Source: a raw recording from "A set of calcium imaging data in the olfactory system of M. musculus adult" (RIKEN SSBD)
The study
The authors use in vivo two-photon GCaMP imaging of sensory neuron cell bodies, their axon terminals in olfactory bulb glomeruli, and mitral/tufted cells, comparing activity during nasal airflow (natural breathing, artificial sniffing or continuous flow) and during odors at several dilutions.

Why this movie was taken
It is one of a series of short scans of the dorsal bulb in a living, anesthetized mouse, showing mitral/tufted cell dendrites in glomeruli labelled with GCaMP3 (brighter when calcium rises). No odor is listed; the airflow condition and sniff times are unknown. Both panels show the same 509 x 56 µm strip, 0.66 µm per pixel. Top: gray fluorescence, fixed contrast, lightly smoothed. Bottom: dF/F against the whole-movie mean, blurred by 5 µm: black no change, red +12%, yellow +32%, white +60% or more, blue -10%, cyan -20%. There are 120 frames, 0.061 s apart (about 7.3 s). Colours are relative to the movie's own mean, not a resting baseline; detector offset is not subtracted, and motion and bleaching are uncorrected, so drift or movement can also produce colour. The recording was not chosen for its content and may be uneventful.

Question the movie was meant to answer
Without a listed odor, does mitral/tufted dendrite fluorescence change over time, and if so, where and with what timing?

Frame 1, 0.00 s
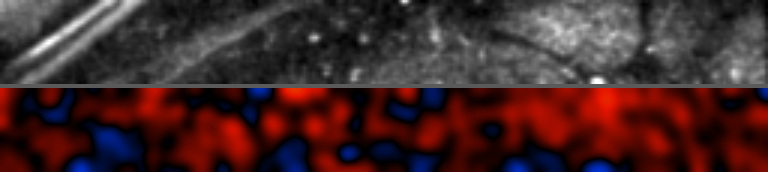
The mitral and tufted cells filmed here are the output neurons of the olfactory bulb. Each typically sends an apical dendrite into one glomerulus, where its tuft receives glutamate from sensory axons that share one odorant receptor. Depolarization opens calcium channels and NMDA receptors, and GCaMP3 brightens as calcium rises, with a decay of several hundred milliseconds that smooths fast spiking. Periglomerular and short-axon cells, unlabelled here, shape this input by inhibition. Other work shows that airflow alone can excite some sensory neurons mechanically and that breathing can pace mitral/tufted cells, so the test is whether particular glomeruli fluctuate without a listed odor.

Labelled dendrites fill a rounded domain roughly 80 µm across, probably a glomerular tuft, separated by dark gaps from neighbouring neuropil. The compact bright spot on its border may be a tufted cell body, while the paired bright strands at the far end could be neuronal processes or labelled tissue beside a vessel.

Calcium signal begins modestly above the movie mean across much of the strip, most continuously over this domain and the adjoining neuropil, with patches below the mean elsewhere. That could be a response already under way, but a single frame cannot separate it from shot noise, later bleaching or a focus shift.

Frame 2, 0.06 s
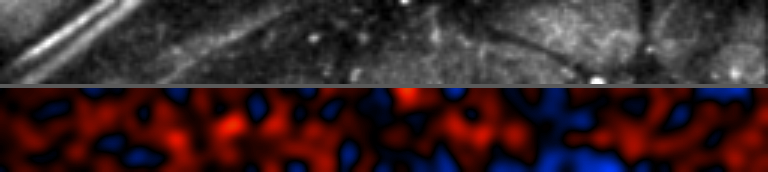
The mitral and tufted dendrites of the rounded, probable glomerular tuft lose calcium signal, from about 10% above the movie mean to about 1% above it in one 61 ms frame, with the part toward the bright possible soma dipping slightly below. The loss is local. The neuropil on both sides, the paired bright strands and the oblique band farther off keep nearly the same brightness, and the tissue does not shift sideways by a measurable amount. A pulse of the brain, or a general drop in light, should have touched those structures too.

The tuft could therefore be on the falling side of a calcium rise that began before the scan, as calcium is pumped out and unbinds from GCaMP3. In beating heart cells GCaMP3 decays in about 220 ms (PMC4630588), so a drop of a tenth in 61 ms is brisk but not out of reach. Two frames cannot exclude a small change of depth under the tuft alone. If airflow drives this tuft, the signal should come back with a later breath.

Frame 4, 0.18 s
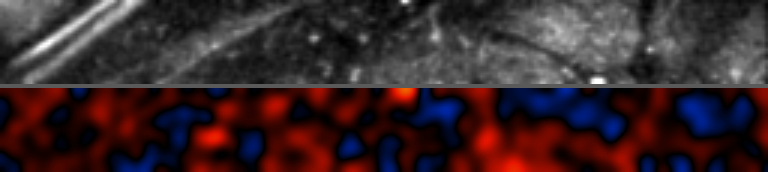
The probable tuft's dendrites pass through a low point in calcium signal and begin to recover. They sit about 7-8% below the movie mean at 0.12 s, with patches near 13%, and return to the mean by 0.18 s. Including the fall before it, the signal dropped over two frames and is now turning upward, as expected if calcium clearance is interrupted by new entry.

The neuropil across the dark gap makes a smaller dip and is about 6% above its mean at 0.18 s. Two glomeruli served by different receptors could share timing if the same breath drives both. It seems to recover ahead of the tuft, but it lies lower in the strip and is probably scanned later within each frame, so that lead need not be biological. The paired strands and the oblique band do not dip, which speaks against a shift of the whole tissue. Inhibition from periglomerular cells could also lower dendritic calcium. Less than 0.2 s of scanning is too short to show a breathing rhythm.

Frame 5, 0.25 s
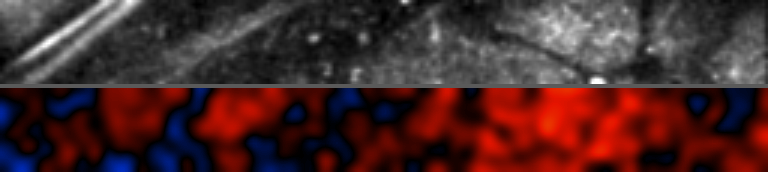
The probable glomerular tuft brightens as a unit, which is what shared sensory input to its mitral and tufted dendrites would produce. Its mean signal goes from the movie mean to about 14% above it in one frame, completing a climb of about 22% from the low point at 0.12 s. Depolarization spreading through the tuft, perhaps at one phase of a breath, could open calcium channels this quickly, since GCaMP3 brightens faster than it fades.

The rise is centred on the tuft. The neuropil across the dark gap stays about 6% above its mean, where it already was one frame earlier, and that beyond the far border gains about 6%. The paired strands and the oblique band do not change with it. The tuft's fine pattern of bright and dark dendrites keeps its layout and simply becomes brighter, whereas a new depth should bring other dendrites into view. Calcium entry is therefore the better explanation, though the cause of the depolarization is not recorded here.

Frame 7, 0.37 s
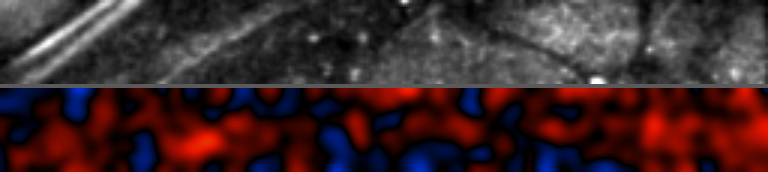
The probable tuft's calcium signal falls away again, more slowly than it rose. It is still about 12% above the movie mean at 0.31 s and about 4% above at 0.37 s, two frames after a rise that took one large step. Fast entry followed by slower clearance is the shape expected of a GCaMP3 signal, and a fall of about 10% of total fluorescence over two frames does not demand anything faster than the indicator. The neuropil across the dark gap also declines, from about 4% above its mean to the mean, which would suit input arriving at both on the same breath.

The neuropil beyond the tuft's far border behaves differently: it climbs to about 9% above its mean at 0.31 s and holds there while the tuft dims. This may be another glomerulus with a slower or more sustained drive. A change in brightness of the whole strip would not raise one domain while its neighbours fall, but a slight tilt of the tissue could favour one over another.

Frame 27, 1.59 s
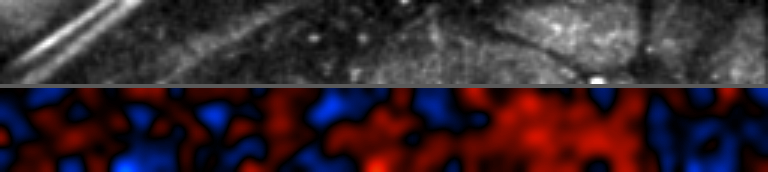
The probable tuft's dendrites now show a repeating calcium cycle. They peak at 0.61, 0.92-0.98, 1.29 and 1.59 s, each time about 10% above the movie mean, with low points 6-12% below it between. The interval of 0.31-0.37 s suits breathing in an anesthetized mouse, usually 2-4 Hz, and airflow is known to drive sensory neurons at this rhythm without odor, partly through mechanosensation (PMC7378796). Most cycles climb in two frames and fall over three or four, as quick calcium entry and slower clearance should.

The neuropil across the dark gap joins each cycle more weakly. The paired strands and the oblique band show no matching rhythm, so movement of the whole tissue with each breath is a poor explanation.

The neuropil beyond the far border carries a slower change. It cycles about a raised level, peaking near 15% above its mean around 0.6 and 1.0 s, then sinks below the mean from 1.41 s and barely joins the rise at 1.59 s. A second glomerulus losing tonic drive would look like this. The paired strands dim by only a few percent, so bleaching alone is too small.

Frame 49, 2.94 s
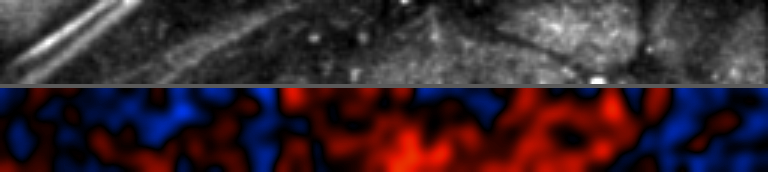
The probable glomerular tuft keeps cycling at a breathing-like pace, with no build-up. Its dendrites peak at 1.96, 2.33 and 2.64-2.70 s, fall to about 10% below the movie mean between, and are rising again at 2.94 s. The peak at 2.64-2.70 s is larger, about 13% above the mean on average and near 20% in parts, and the low point after it is shallow, about 4% below. The intervals of 0.31-0.37 s are slower than a typical mouse heartbeat, so breathing is the likelier pacemaker.

The neuropil across the dark gap peaks with the tuft, and at 2.94 s it is the brighter of the two, about 13% above its mean. Two glomeruli could receive airflow-driven input on the same breath and differ in its strength. The neuropil beyond the far border still joins more weakly and stays near or below its mean.

Whole-tissue movement gains no support. The oblique band flickers without following the tuft, and the paired strands hold steady. Each fall lasts two to four frames, which GCaMP3 can follow if calcium never returns to rest between breaths.

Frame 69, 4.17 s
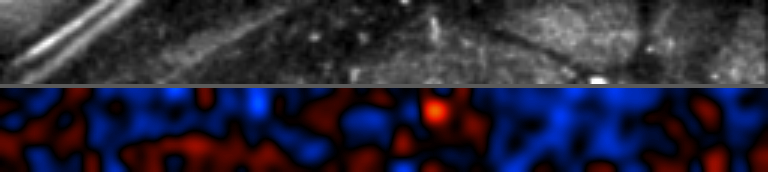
A short process at the edge of the neuropil across the dark gap now carries a calcium signal that outlasts the shared cycle. About 9 µm of it is involved. It is near baseline at 3.74 s, jumps about 30% above its earlier brightness at 3.80 s, reaches about 55% at 3.92 s, holds near 50% through 4.05 s, and is still about 35% up at 4.17 s. Neighbouring tissue does not brighten with it, and the process was faintly visible in the same place beforehand. A burst of spikes or local calcium entry in one mitral or tufted dendrite is therefore the likeliest reading, though a small process moving into focus by itself remains possible.

The tuft keeps its own rhythm through this event. It peaks at 3.00, 3.31-3.37, 3.68 and 4.05 s, most strongly at 3.31-3.37 s, about 16% above the movie mean, and weakly at 4.05 s, about 7%. The deepest low point, 14% below at 3.92 s, extends into the neuropil on both sides. That cycle still climbs in two frames and falls over three, so the asymmetry of fast entry and slower clearance holds.

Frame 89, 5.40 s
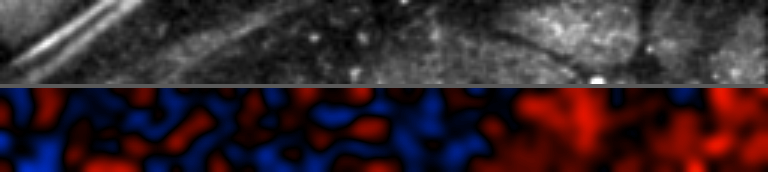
The thin process gives up its signal gradually, while the tuft goes on cycling. The process is still about 25-30% above its earlier brightness from 4.23 to 4.41 s, about 13% at 4.54 s, and back to baseline by roughly 4.8 s. The decline has a time constant near 0.45 s and does not pulse with the tuft. Slow clearance of calcium after a burst in one dendrite would produce this, and a process drifting out of focus fits less well, since its neighbours do not change with it.

The probable tuft peaks at 4.41, 4.72, 5.03 and 5.40 s, about 6-11% above the movie mean on average, with a weaker, shallower cycle around 5.0 s. The clearest fall, from 5.03 to 5.27 s, takes four frames and ends 12% below the mean; the recovery takes two. Fast entry and slower clearance continue to describe it.

The neighbours diverge at 5.40 s. Neuropil beyond the far border rises to about 10% above its mean, while that across the dark gap hardly rises. Breath-paced input to separate glomeruli can differ in strength from one breath to the next, and a focus shift common to all should not split them this way.

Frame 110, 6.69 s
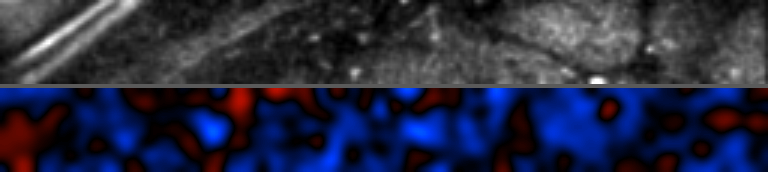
The probable glomerular tuft is still cycling, and two kinds of low point now stand apart. Its dendrites peak weakly at 5.76 and 6.07 s, about 5-7% above the movie mean, then more strongly at 6.44 s, about 13% on average and near 20% in parts. The low point at 5.95 s is deep, about 15% below, and is shared by the neuropil across the dark gap and beyond the far border. The one after 6.56 s is shallower and lasts two frames, at about 7% below.

A rise from 9% below to 10% above in one frame, at 6.31-6.38 s, followed by a decline over three or four frames, is what a synaptic volley and slower calcium clearance would give. The neuropil across the dark gap joins this rise, whereas that beyond the far border barely does, unlike at 5.40 s. Variable coupling suggests that neighbouring glomeruli get their own strength of input on each breath.

A weak breath or shared inhibition could make the deep common low point. The paired strands dim by only about 2-5% around 5.9-6.1 s, so a small change of focus or light may add to it but cannot supply the whole swing.

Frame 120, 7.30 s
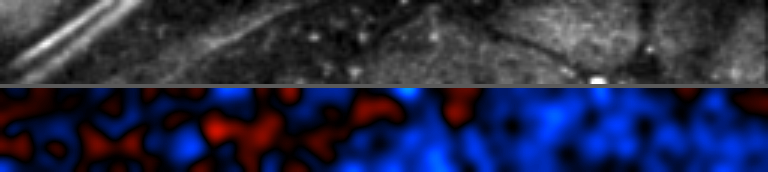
The tuft's dendrites finish the movie with two more breath-paced rises and no lasting response. The first peaks at 6.74 s, about 11% above the movie mean. After a low point 14% below at 6.99 s, the second reaches only about 6% above at 7.12 s and fades to 11% below by 7.30 s. Measured from its low point, that last rise is still about 20%, much like earlier ones, so the swing has not shrunk; it rides on a lower level.

The neuropil on both sides joins it. Signal climbs by about 15% across the dark gap and by about 10% beyond the far border, though neither rises much above its own mean because the starting level was low. The low points at 6.93-6.99 and 7.30 s are likewise shared. Weaker tonic drive or shared inhibition could lower several glomeruli together, with slight bleaching adding a few percent. The paired strands and the oblique band do not follow the cycle.

Overall, dendritic fluorescence fluctuates at a breathing-like pace, confined to glomerular neuropil and strongest in this tuft. Rhythmic calcium entry is the best explanation. What drives it cannot be read without a breathing record.

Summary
Mitral and tufted cells gather sensory input through glomerular dendritic tufts, where depolarization admits calcium and GCaMP3 reports it. Here, one probable tuft, about 80 µm across, cycled throughout. It went through about 22 bright phases in 7.3 s, one every 0.34 s or 2.9 Hz, a plausible breathing rate under anesthesia. From low point to peak, most cycles gained about 20% of mean fluorescence, climbing in roughly two frames and falling over three or four. The highest peak was at 3.31-3.37 s, and weak ones came near 4.05 and 5.76 s, without build-up. Neuropil on both sides shared the rhythm at about two thirds and one third of the tuft's strength. Neuropil beyond the far border also sat high for the first 1.3 s, then sank. A thin process brightened by about half at 3.80-4.05 s and faded by about 4.8 s. Late low points, as at 6.99 and 7.30 s, spread across the tuft and its neighbours.

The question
Answered for fluorescence, partly for cause. Without a listed odor, signal changes in glomerular neuropil, most strongly in the probable tuft, at 2.9 Hz. Once the delay of line scanning is allowed for, the three domains cycle in step. The kymograph shows the timing best.

Calcium is the better explanation. The paired strands show essentially no such rhythm (about 0.1%, against 10% in the tuft), the oblique band does not follow the tuft, tissue shifts sideways by less than 0.5 µm, and the tuft's dendritic pattern keeps its layout as it brightens. The fast rise and slower fall suit GCaMP3, which decays in about 220 ms in beating heart cells (PMC4630588), if calcium does not return to rest between cycles. Three other scans in the series also pulse at 2.7-2.9 Hz; in one, a single domain pulses beside a bright mass that does not. A local change of depth is not fully excluded. No breathing or airflow record accompanies the scan, so the pacemaker is inferred. Other work finds sniff-locked calcium signals in mitral and especially tufted cells without odor (PMC7378796). Because the reference is the movie mean, a steady elevation of calcium would be invisible.

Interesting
First, the domains share timing but not strength. The tuft's swing stays near 20%, while its neighbours vary more from cycle to cycle: at 5.40 s neuropil beyond the far border rises by about 13% and that across the dark gap by about 5%, and at 1.59 s the order is reversed. Glomeruli may differ in airflow sensitivity, or inhibition may vary from breath to breath. Confidence is moderate for the difference in strength, low for the reason. Recording breathing during controlled artificial sniffs, compared with blocked nasal flow, would test it.

Second, neuropil beyond the far border loses about 10% of its signal between 1.0 and 1.5 s, more than the few percent seen in the strands. It could be fading tonic input or a small tilt of the tissue. Confidence is low. A calcium-insensitive red marker with volumetric imaging would separate them.

Third, the thin process rises within two or three frames and decays with a time constant near 0.45 s, independent of the shared rhythm and of its surroundings. A spike burst in one mitral or tufted dendrite is likely, but it was seen once, so confidence is moderate at best. Sparse labelling with electrical recording from the same cell would decide.

